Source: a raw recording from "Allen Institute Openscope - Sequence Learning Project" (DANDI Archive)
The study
Head-fixed mice on a running wheel passively watch three 2 s natural movie clips (A, B, C) while a multi-plane two-photon microscope images four visual cortical areas at two depths each. Random-order sessions come before and after training on the fixed sequence A-B-C. The study asks whether cortical neurons come to predict a learned sequence, and whether this is common to several areas.

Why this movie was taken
It is one of many recordings, not chosen for its content; a random-order session with no earlier training on record, 62 min in. Awake male mouse 680787, 96 days old (Cux2-CreERT2;Camk2a-tTA;Ai93), primary visual cortex, 171 µm deep. GCaMP6f in upper-layer excitatory neurons brightens when a cell fires. Left: fluorescence, fixed contrast. Right: dF/F against each pixel's median in this clip, black 0% to white +42%, so decreases and steady signals do not show; flickering speckle is noise. 142 frames, 0 to 59.26 s, about 0.42 s apart, each averaging 4 raw frames; motion-corrected, smoothed; pixels 1.2 µm. Onsets (s): C -1.2, grey 0.8, B 2.8, grey 4.8, B 6.8, 8.8, 10.8, 12.8, grey 14.8, A 16.8, B 18.8, grey 20.8, C 22.8, grey 24.8, B 26.8, A 28.8, grey 30.9, C 32.9, grey 34.9, B 36.9, 38.9, 40.9, grey 42.9, A 44.9, grey 46.9, A 48.9, C 50.9, A 52.9, B 54.9, C 56.9, 58.9. Recorded running speed: 0 throughout.

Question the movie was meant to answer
Which cells, if any, change in fluorescence, when, and is there any relation to the clips or grey screen?

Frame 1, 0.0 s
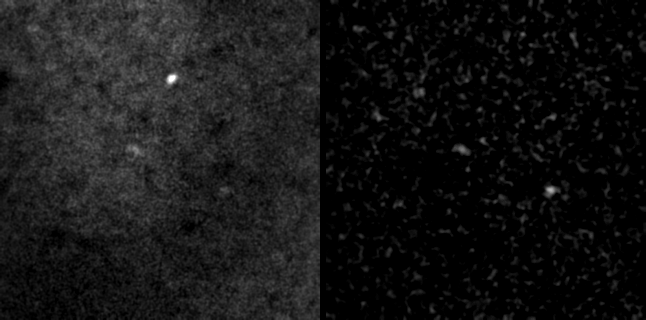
These are excitatory pyramidal neurons in the upper layers of primary visual cortex of an awake, stationary mouse. They receive visual input relayed through thalamus and layer 4, along with local recurrent input and feedback from higher areas. When a neuron spikes, calcium enters through voltage-gated channels and binds GCaMP6f, which brightens within tens to hundreds of milliseconds and fades over roughly a second as calcium is cleared. Upper-layer firing is typically sparse, so few cells should be lit at once. Clips and grey periods come in random order with no prior training on record, so this minute can probe visual drive and spontaneous firing, but not a learned sequence.

Clip C has been on for 1.2 s, and most of the population is quiet, its resting indicator blending into dim neuropil. Two somata stand above their own medians: a ring-shaped cell near the centre, its dark middle consistent with a nucleus excluding GCaMP, and a smaller one to its right that shows the stronger dF/F. Two weaker patches up and left of the ring-shaped cell are uncertain. The brightest body shows no dF/F rise, so it is at or below its usual level, perhaps an indicator-overfilled cell. A single frame cannot attribute this activity to C.

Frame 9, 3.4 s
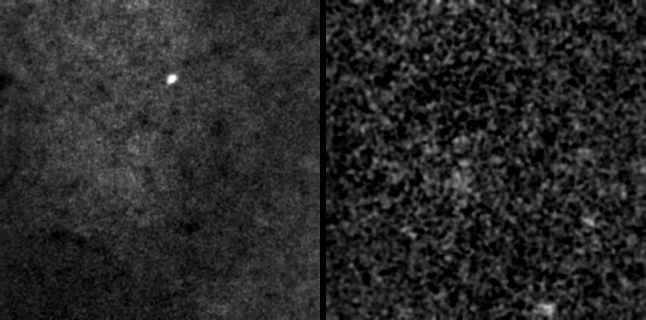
The labelled network has moved from sparse firing to a broad, shared rise soon after clip B began. The ring-shaped cell and the smaller cell to its right fell back within about 0.4 s, fitting calcium clearance after a brief burst of a few spikes. Another cell toward the lower right lit once near the end of C. As C gave way to grey, three somata in the upper field brightened together and were almost gone 0.4 s later; each frame averages 0.4 s, so their firing probably began in the last moments of C. Through the rest of grey no soma clearly stood out.

As B began, a different lower-right soma brightened briefly, and a patch just below the ring-shaped cell rose weakly. By 3.4 s, 0.6 s into B, that patch is broader, the ring-shaped cell is faintly up again, and a cell at the bottom edge and a spot toward the lower right stand out. The widespread rise between somata is about 8% in dim and bright tissue alike, so it scales with the resting indicator instead of adding equal light everywhere. That favours synchronous calcium in labelled dendrites and axons, as visual drive would produce. An arousal change, a spontaneous population event or a small focus shift could also contribute; repeats of B will test this.

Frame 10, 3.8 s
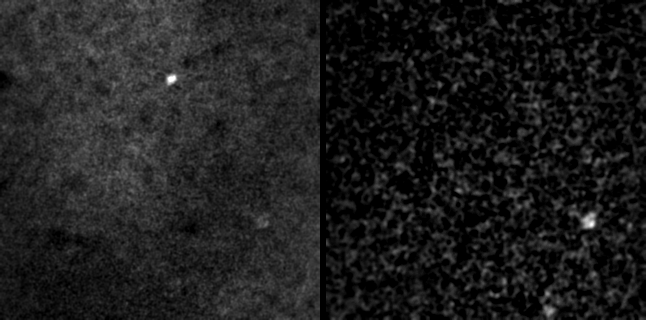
Activity in this patch of cortex has narrowed from the shared rise toward one strongly active neuron, 1.0 s into clip B. The lower-right cell that was only a small spot at 3.4 s now fills a soma-sized area and stands out in raw fluorescence too, so calcium has kept building, probably from several closely spaced spikes. The bottom-edge cell is still above its median but weaker, while the ring-shaped cell and the patch below it have sunk back into the background.

The widespread rise between somata has roughly halved within one 0.4 s step, leaving about 4 to 5% across the tissue. A brief synchronous volley soon after clip onset could decay this quickly with GCaMP6f. What remains is almost as large in dim tissue as in bright tissue, though, so some screen light or a small focus shift is still possible, and the neuropil reading should be held loosely. The lower-right cell may prefer a feature in this part of B, or be firing spontaneously; the B repeats from 6.8 s can separate these.

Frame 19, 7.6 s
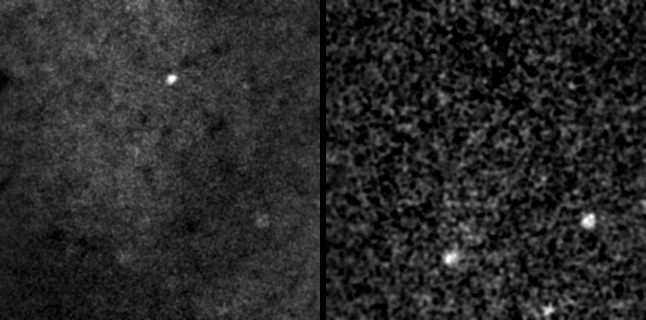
The same neurons have fired again at nearly the same point in clip B, the first sign here of stimulus-locked activity. The lower-right cell was still lit at 4.2 s, fell silent by 4.6 s and through the grey period, and is strongly lit again 0.8 s into the second B, together with the bottom-edge cell; both were active 0.6 to 1.0 s into the first. Probably both receive input tuned to a feature shown then, though two trials cannot exclude coincidence. A soma lower-left of them has joined in, so responses may vary between trials.

Late in the first B, other cells joined: one on the left and two at the top edge rose by 4.2 s, and one of the top-edge pair stayed lit to 4.6 s. A neighbouring left soma, about 20 µm from the first, lit only 0.2 s into grey and was gone 0.4 s later, so its spikes probably came at the very end of B.

The diffuse signal returned at 4.2 s, collapsed by 4.6 s while B was still on, stayed low in grey and is up again now. It therefore follows moments within the clip, through neuropil drive, screen light or both, but light could not pick out single somata.

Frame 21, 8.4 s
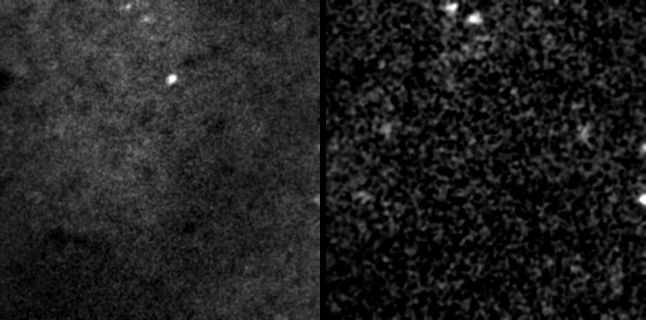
The population has handed over from its early-B cells to a different set 1.6 s into the clip. The lower-right, bottom-edge and lower-left somata dropped to faint traces by 8.0 s and are gone by 8.4 s, as expected if each fired a brief burst and calcium was then cleared. Two somata near the top edge have now risen, visible in raw fluorescence too, and one of them also lit from 1.4 s into the first B. This repeat strengthens the case for stimulus locking: probably each group is driven by features arriving at different moments of the movie, though local recurrent input could help pass activity on.

Two right-edge spots are also strong, but cells cut by the border are sensitive to small shifts. Patches on the left and right are weak, so a return of the left somata is uncertain.

The diffuse signal has fallen from its 0.8 s peak while B continues, as it did within the first B; changing scene content could explain this through either neuropil drive or luminance.

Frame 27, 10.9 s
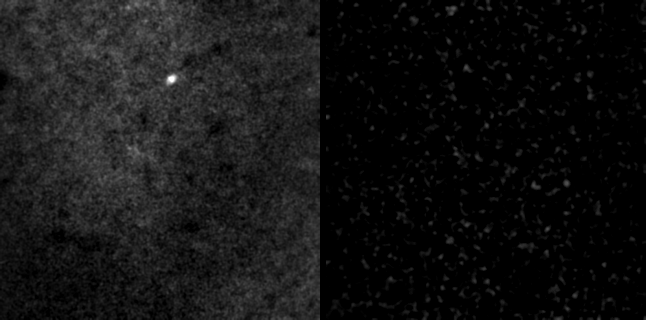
The late-B neurons have fired again, while the early-B neurons have largely skipped a trial. The two top-edge somata were both strongly lit 1.7 s into the third B, matching 1.6 s into the second, and fell to faint traces by 10.9 s, 0.1 s into the fourth. That supports late-B tuning, with calcium cleared quickly after a brief burst. The left one of the pair had been brightest at the previous restart, 8.8 s, so it was still gaining calcium at the very end of the second B; it faded by 9.7 s.

The lower-right and bottom-edge cells stayed dark at 0.4 and 0.9 s, with only weak lower-right patches at 1.3 s. Probably their drive sits near spike threshold, or repetition has adapted their input; their locking to early B is now less secure. Neither right-edge spot returned strongly late in B, so a fixed response there is unsupported.

The diffuse signal rose and fell from frame to frame within this clip. Such steps are within reach of GCaMP6f after brief input, so their speed alone does not decide between neuropil activity, screen light and small focus changes.

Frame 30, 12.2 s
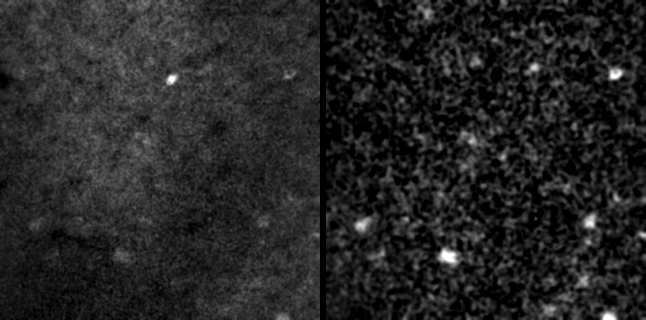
The local population has shifted from near silence to its most widespread somatic firing so far, recruiting cells one after another during the fourth B. At 0.5 s into the clip, an upper-right soma and one left of centre in the lower field begin to rise; the lower one sits where the lower-left soma fired early in the second B. By 1.0 s it is strong, joined by the lower-right soma and a right-edge spot. By 1.4 s the first upper-right soma has faded while a different one nearer the edge is bright, and a soma far left in the lower field and another at the bottom edge are up. The lower cell stays strong and is visible in raw fluorescence, so it probably fired repeatedly.

The far-left soma is not one of the left somata lit around the end of the first B, which lay much higher, and the bottom-edge soma lies well to the right of the earlier bottom-edge cell, which shows no clear response so far. Each trial of B thus draws partly new cells alongside repeating ones. The top edge shows only a weak patch, though its strong responses came slightly later, at 1.6 to 1.7 s.

The diffuse signal climbs gradually this time to about 7% in dim and bright tissue alike, which favours neuropil drive; its high level at 1.4 s also matches the first B.

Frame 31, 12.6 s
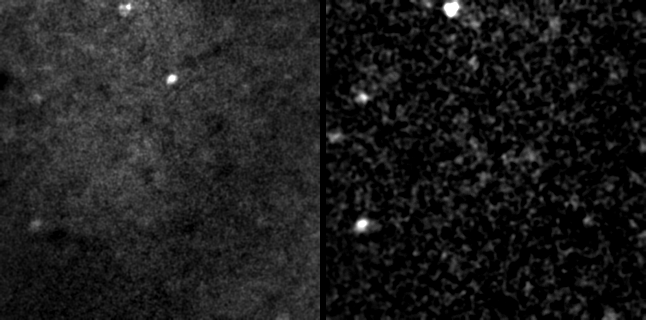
The late-B neurons have taken over again 1.8 s into the fourth B. One top-edge soma has gone from near background to very bright in a single 0.4 s step, bright in raw fluorescence too. Top-edge cells have now been active late in all four B clips, so locking to a late-B feature is the best-supported response here. The second top-edge soma is dark this time, so the pair need not fire together.

The far-left soma of the lower field has brightened further since 1.4 s, which suggests sustained or repeated spiking; it was silent in the three earlier B clips, so a preference for late B is not yet established. An upper-left soma has joined it.

The strong lower cell and the upper-right cell have lost their signal, while the lower-right and bottom-edge cells are only faint. Spiking probably stopped and calcium was cleared, though so complete a loss in 0.4 s is fast for GCaMP6f, so a small local focus change could have added to it. The diffuse signal fell as well.

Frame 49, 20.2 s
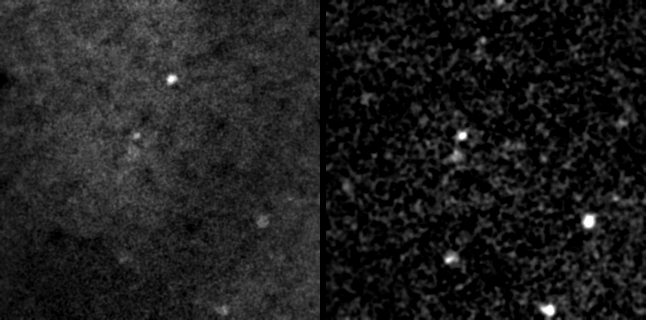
Cells that favour B fell silent through grey and most of A, then several fired together again 1.4 s into the sixth B. The fifth B had run in the usual order: the lower cell left of centre led, a small central soma lit strongly from 1.1 s, the lower-right soma gave its brightest response so far at 1.5 s, and the top-edge and upper-left somata that ended the fourth B followed at 1.9 s. Such firing on a fourth consecutive B argues against simple adaptation. The lower, central and lower-right cells are lit again now, and the bottom-edge cell, at most weak in the fifth B, is strong. I called some of these cells early-B; mid-B with variable timing fits better.

The top-edge cell was only a trace 0.3 s into grey, consistent with residual calcium, and later in grey no soma stood out. In A, a soma just above the steadily bright body lit 1.3 s in, and at 1.7 s a left-edge soma was intense; that left-edge cell had also fired as the fourth B gave way to the fifth, so it is not specific to A. A soma below centre then became the brightest yet 0.1 s after the A-to-B switch, and was dark by 1.0 s into B. It probably fired late in A, since B had barely begun. The A at 28.8 s can test this.

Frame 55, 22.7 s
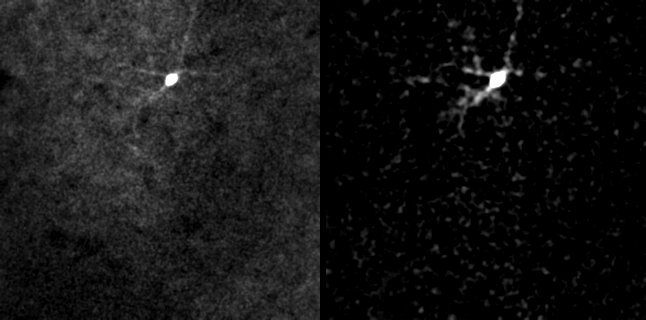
One strongly labelled neuron has fired a powerful burst at the end of grey, while the rest of the population is quiet. Its soma brightens sharply in one 0.4 s step and calcium signal appears along its dendrites, including a long upward process. Backpropagating spikes opening dendritic calcium channels probably explain this, with dendritic spikes a possible addition. This is the steadily bright body I suggested might be overfilled; it is clearly still able to respond. Firing nominally 0.1 s before C suggests spontaneous activity, although frame averaging may blur that timing; later C onsets can test it.

Late in the sixth B, the mid-B cells had mostly faded, while a left-edge soma lit strongly at 1.8 s. Its signal declined over about a second of grey, as gradual calcium clearance predicts. The central soma faded sooner. The top-edge cells stayed dark in that late-B sample, so their response is less reliable than I implied.

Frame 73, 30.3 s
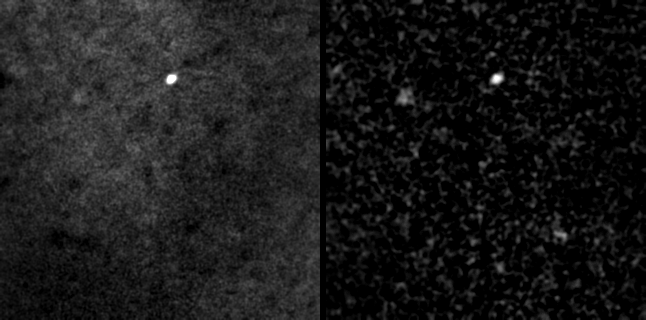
The strongly labelled neuron has fired a second large burst, straddling the switch from grey to B. After the first burst its dendritic signal was almost gone by 0.7 s into C and its soma had faded by early grey, so C's onset did not keep it active. The soma recovered partly from 0.8 s into grey, became intense 0.3 s before B with weak dendritic signal, and 0.1 s into B its dendrites carried the strongest calcium signal so far, along the long upward process and side branches. Firing probably built up and then reached a high enough rate for spikes to open calcium channels far into the dendrites. The soma stayed intense through B and dimmed through A, slower than after the first burst, suggesting a larger calcium load, further spikes or heavy indicator buffering. Both bursts began before the clip that followed, which favours spontaneous firing over a response to clip onset.

Probably the same lower cell left of centre fired 0.9 to 1.4 s into the seventh B and was dark by early A, supporting mid-B drive, while the top-edge cells missed this B. The left-edge soma fired late in C and faded in grey; it has now been lit late in A, B and C. Soon after, a soma near the bottom edge and one below centre lit during grey, probably spontaneously.

An upper-left patch is moderately lit now, but no soma below centre is strong 1.5 s into A, leaving only A's final half second untested.

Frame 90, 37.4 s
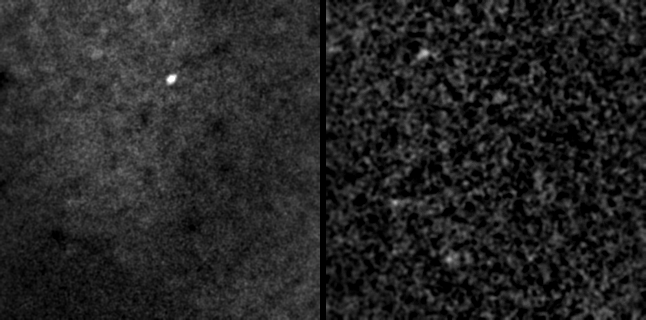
A late-A response has recurred, after which the local population falls nearly silent until a new, weak response to B. The soma below centre that lit around the end of the first A is intense again 1.9 s into the second A, still lit 0.2 s into grey and dark by 0.6 s. Two A clips out of two now fit drive by A's closing scene, with calcium then cleared. A right-edge soma lit beside it in time.

The strongly labelled neuron's calcium declines overall: its soma is dim 0.6 s into grey, still dim just before C, and close to its median 0.7 s into C. It shows no late-grey burst this time, so its bursts are not reliably tied to the end of grey.

As C gives way to grey, that same right-edge soma is intensely lit, in raw fluorescence too, alongside a weaker soma left of centre. Both are dark by 1.2 s into grey. Their firing probably began late in C; since the right-edge cell fired late in A as well, it is not specific to either clip.

At 0.5 s into B, an upper-left soma and the lower cell left of centre rise modestly. The diffuse signal has also returned, as at 0.6 s into the first B, supporting a link to early-B content, and it again scales with resting brightness, as neuropil activity would.

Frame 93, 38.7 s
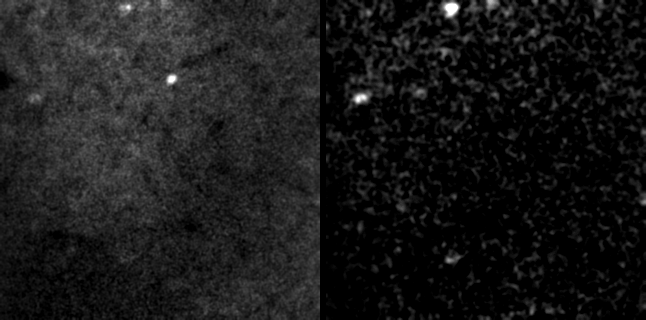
The population has run through clip B again in its usual order, from mid-B neurons to late-B neurons. At 0.9 s into the eighth B, a lower-left soma is strong, with one of the top-edge pair also lit, earlier than usual for it, and a soma just below the strongly labelled neuron weakly up. By 1.3 s these have faded, while the lower cell left of centre, only a weak patch at 0.5 s, is strong in both dF/F and raw fluorescence. The bottom-edge cell and a neighbour join it, as does a right-edge spot at the place where one lit late in the second B.

By 1.8 s these are faint or gone. The other top-edge soma has become intensely bright and the upper-left soma is strongly lit, the same two cells that fired late in the fourth and fifth B. This restores confidence in late-B drive after misses in the sixth and seventh B, though firing remains probabilistic.

The diffuse signal has dropped at this same phase as in the fourth B, fitting scene-linked neuropil drive or light. That drop also exaggerates how fast the mid-B cells fade. The strongly labelled neuron shows no burst, so B does not reliably recruit it.

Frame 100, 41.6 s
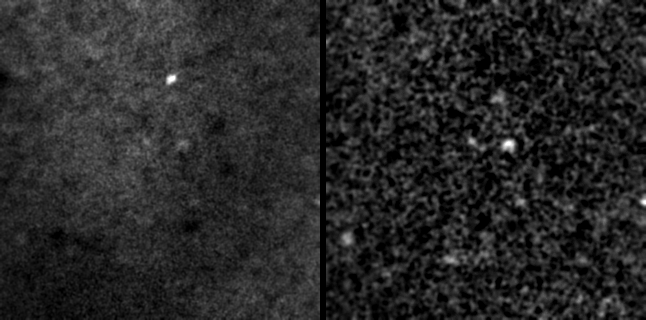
The population is replaying clip B twice with different neurons taking part, so responses to the same movie remain probabilistic. The top-edge soma's signal falls to a trace 0.2 s into the repeat and is weak at 0.6 s, consistent with calcium clearance, while the upper-left soma is already dark. At 0.6 s the soma just below the strongly labelled neuron, weakly up 0.9 s into the previous B, is strong, and a smaller one to its left lights up. By 1.4 s only weak responses remain, including the bottom-edge cell, and at 1.9 s the late-B cells are dark. Adaptation could explain that miss, but so could ordinary variability.

After the next restart, a lower-right soma fires alone at 0.3 s and is dark by 0.7 s, when a central soma, not the one seen in the fifth and sixth B, is strong. The soma below the strongly labelled neuron is weakly up again, its third B in a row, hinting at early-B drive. The diffuse signal is again high around 0.6 and 1.4 s and low late, though its size differs between the repeats; fixed screen light alone would not vary like that, so neuropil drive probably contributes.

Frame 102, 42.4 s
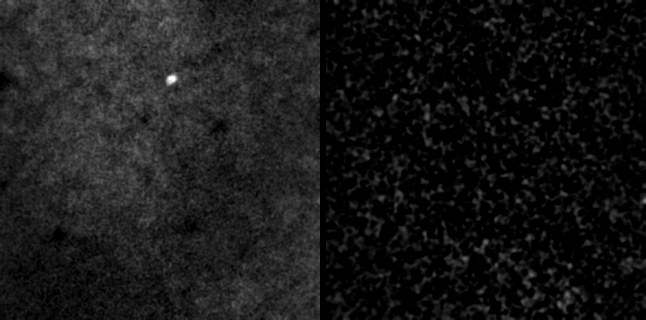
The population has nearly fallen silent midway through the tenth B, the third in a row. The central soma loses its signal within 0.4 s, as do its smaller left neighbour and the soma below the strongly labelled neuron. A brief burst followed by calcium clearance probably explains this, although the loss is fast for GCaMP6f. At 1.1 s into B a lower-right soma near the bottom edge is modestly lit, but it does not coincide with the mid-B bottom-edge or lower-right cells. Those two and the lower cell left of centre stay dark or nearly so when they would usually fire. By 1.5 s only faint lower-right traces remain.

Adaptation to repetition could explain this weak trial, but the widest firing came on an earlier third consecutive B, so fluctuating excitability or arousal is at least as plausible. The diffuse signal has dropped across the field, again about 1.6 s into B, supporting a scene-linked component; this drop could also hide weak residual somatic calcium.

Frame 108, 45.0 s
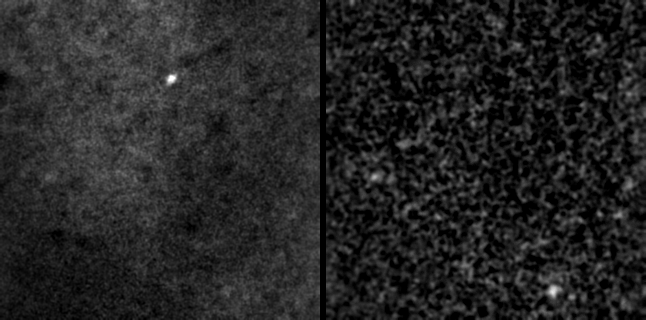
The local population stays almost silent through the end of B and the grey period, then begins to fire as A comes on. At the B-to-grey switch a lower right-edge soma is lit, but it has gone within 0.4 s, consistent with a brief burst, though its place at the border makes it sensitive to small shifts. The top-edge and upper-left cells stay dark late in B, so late-B drive failed for a second repeat running. Adaptation or lower excitability could explain that.

During grey only a weak upper-left spot appears, 1.2 s in, and the strongly labelled neuron shows no late-grey rise, supporting spontaneous bursting.

At 0.1 s into A a soma near the bottom edge is bright, with a weaker one on the left. A fast onset response is possible, but firing may have begun just before A. The diffuse signal rises simultaneously across the field by about 7%, in dim and bright tissue alike, and more than at the onsets of the two earlier A clips. Scaling with the indicator and varying between repeats favour neuropil drive over fixed screen light, though a focus change remains possible; the A at 48.9 s can test this.

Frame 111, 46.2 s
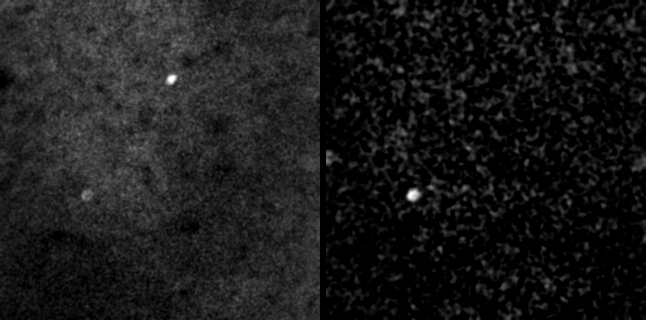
Clip A is being carried by one or two cells at a time, with a single strongly active neuron 1.3 s into the clip. A soma left of centre rises from near background to intense dF/F within 0.4 s. In raw fluorescence it forms a ring, as expected when GCaMP6f is excluded from the nucleus, so a brief burst of several spikes is likely. It lies nearly 100 µm from the lower cell I linked to mid-B, so it is a different neuron, and that lower cell stays dark here. No comparable response came 1.5 s into the previous A, so spontaneous firing remains possible.

The bottom-edge soma and its left companion, lit at A's onset, are dark by 0.5 s. A right-edge soma then brightens and fades over the next 0.8 s, consistent with calcium clearance. The diffuse signal falls as A continues, so its onset rise was transient. The A clips at 48.9 and 52.9 s can test both responses.

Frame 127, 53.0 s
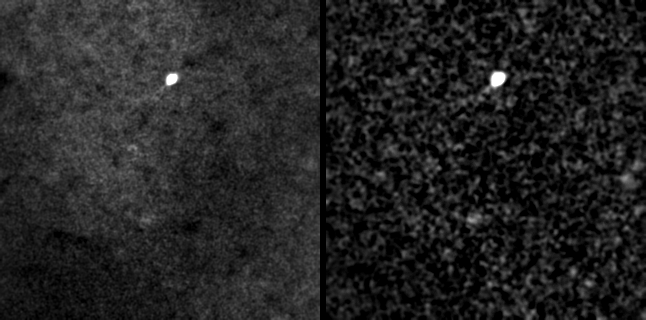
A late-A neuron fires for the third A running, and then the strongly labelled neuron bursts twice. The soma below centre lights 1.8 s into A and stays lit 0.2 s into grey, just as it marked the end of both earlier A clips, so late-A drive is now well supported; a neighbour joins it briefly.

The strongly labelled neuron is at its median 1.0 s into grey, faintly up at 1.4 s, and at 48.8 s, just before the next A, fires a large burst with calcium along its dendrites, probably from backpropagating spikes. It dims through A to a low level in C, rises again 1.6 s into C with weaker dendritic signal, and is brighter at 53.0 s as A begins. Three bursts have now started late in grey and one late in C. All rose before the next clip, which favours spontaneous bursting over onset drive, but they all peaked close to a stimulus change, so a link to transitions cannot be dismissed on four events.

In the fourth A, a soma just above the strongly labelled neuron is strong 1.1 s in; it also lit 1.3 s into the first A, hinting at mid-A drive. A lower-right soma fires 0.7 s in. The soma strong at 46.2 s stays dark at that phase, the bright bottom-edge cell does not return at onset, and the late-A soma misses this clip. The diffuse signal does rise again at A's onset, supporting a scene-linked component.

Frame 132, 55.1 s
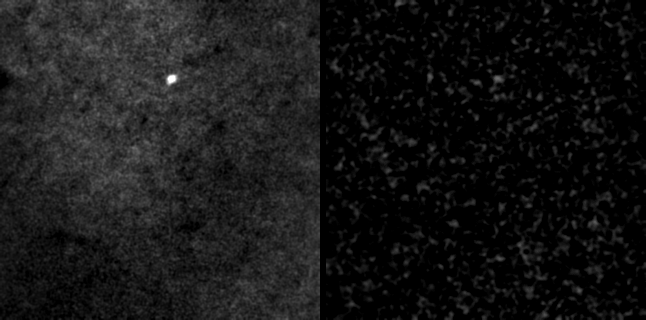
The strongly labelled neuron falls silent after its burst, and clip A again recruits only a few neurons briefly. Its soma dims step by step through A and is nearly at its median 0.2 s into B. This smooth decline over about 2 s, with the dendritic signal gone first, fits calcium clearance without a further large burst and argues against sustained A drive.

The soma just above it lights 0.9 s into A, as it did 1.1 and 1.3 s into two earlier A clips, so mid-A drive gains some support. A right-edge soma, already weakly up at A's onset, brightens at 0.5 s and is dark by 0.9 s; it lies about 20 µm from the one active in the 44.9 s clip, so early-A drive is unsupported. At 1.3 s, a soma below the strongly labelled neuron becomes intense within one step, visible in raw fluorescence too, and an upper-left soma lights more weakly; both are fading by 1.7 s, suggesting brief bursts. The ring-shaped soma that dominated at 46.2 s stays dark at this same phase, weakening its A drive, and the late-A soma below centre misses a second A.

The diffuse signal was again high at A's onset and fell soon after, favouring a scene-linked component of still uncertain origin.

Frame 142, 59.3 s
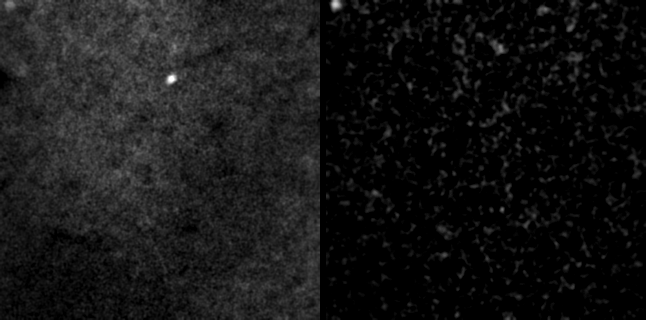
The network runs through B once more with a few brief, separate bursts, then fires only sparsely in C. One second into B, a soma above the strongly labelled neuron is intense while the bottom-edge cell only begins to brighten. By 1.4 s the first is nearly dark and the bottom-edge cell is very bright, in raw fluorescence too, so its mid-B drive gains support. At 1.8 s a top-edge soma is weakly up, at its usual late-B time, and a right-edge soma is lit. The lower cell left of centre stays dark, so recruitment remains probabilistic. The diffuse signal is again high at 1.4 s, fitting a scene-linked component.

A soma just below the strongly labelled neuron is intense 0.3 s into C and gone by 1.1 s. It is dark 0.4 s into the repeated C, so C-onset drive is unsupported; firing may have begun late in B. At the very end of C several somata light, including the pair that lit together as the 32.9 s C ended, which hints at late-C drive. An upper-left corner soma among them is still lit now. The strongly labelled neuron stays near its median.

Across the minute, the best evidence for stimulus locking is variable mid- and late-B firing and one soma at the end of A, alongside probably spontaneous bursts.

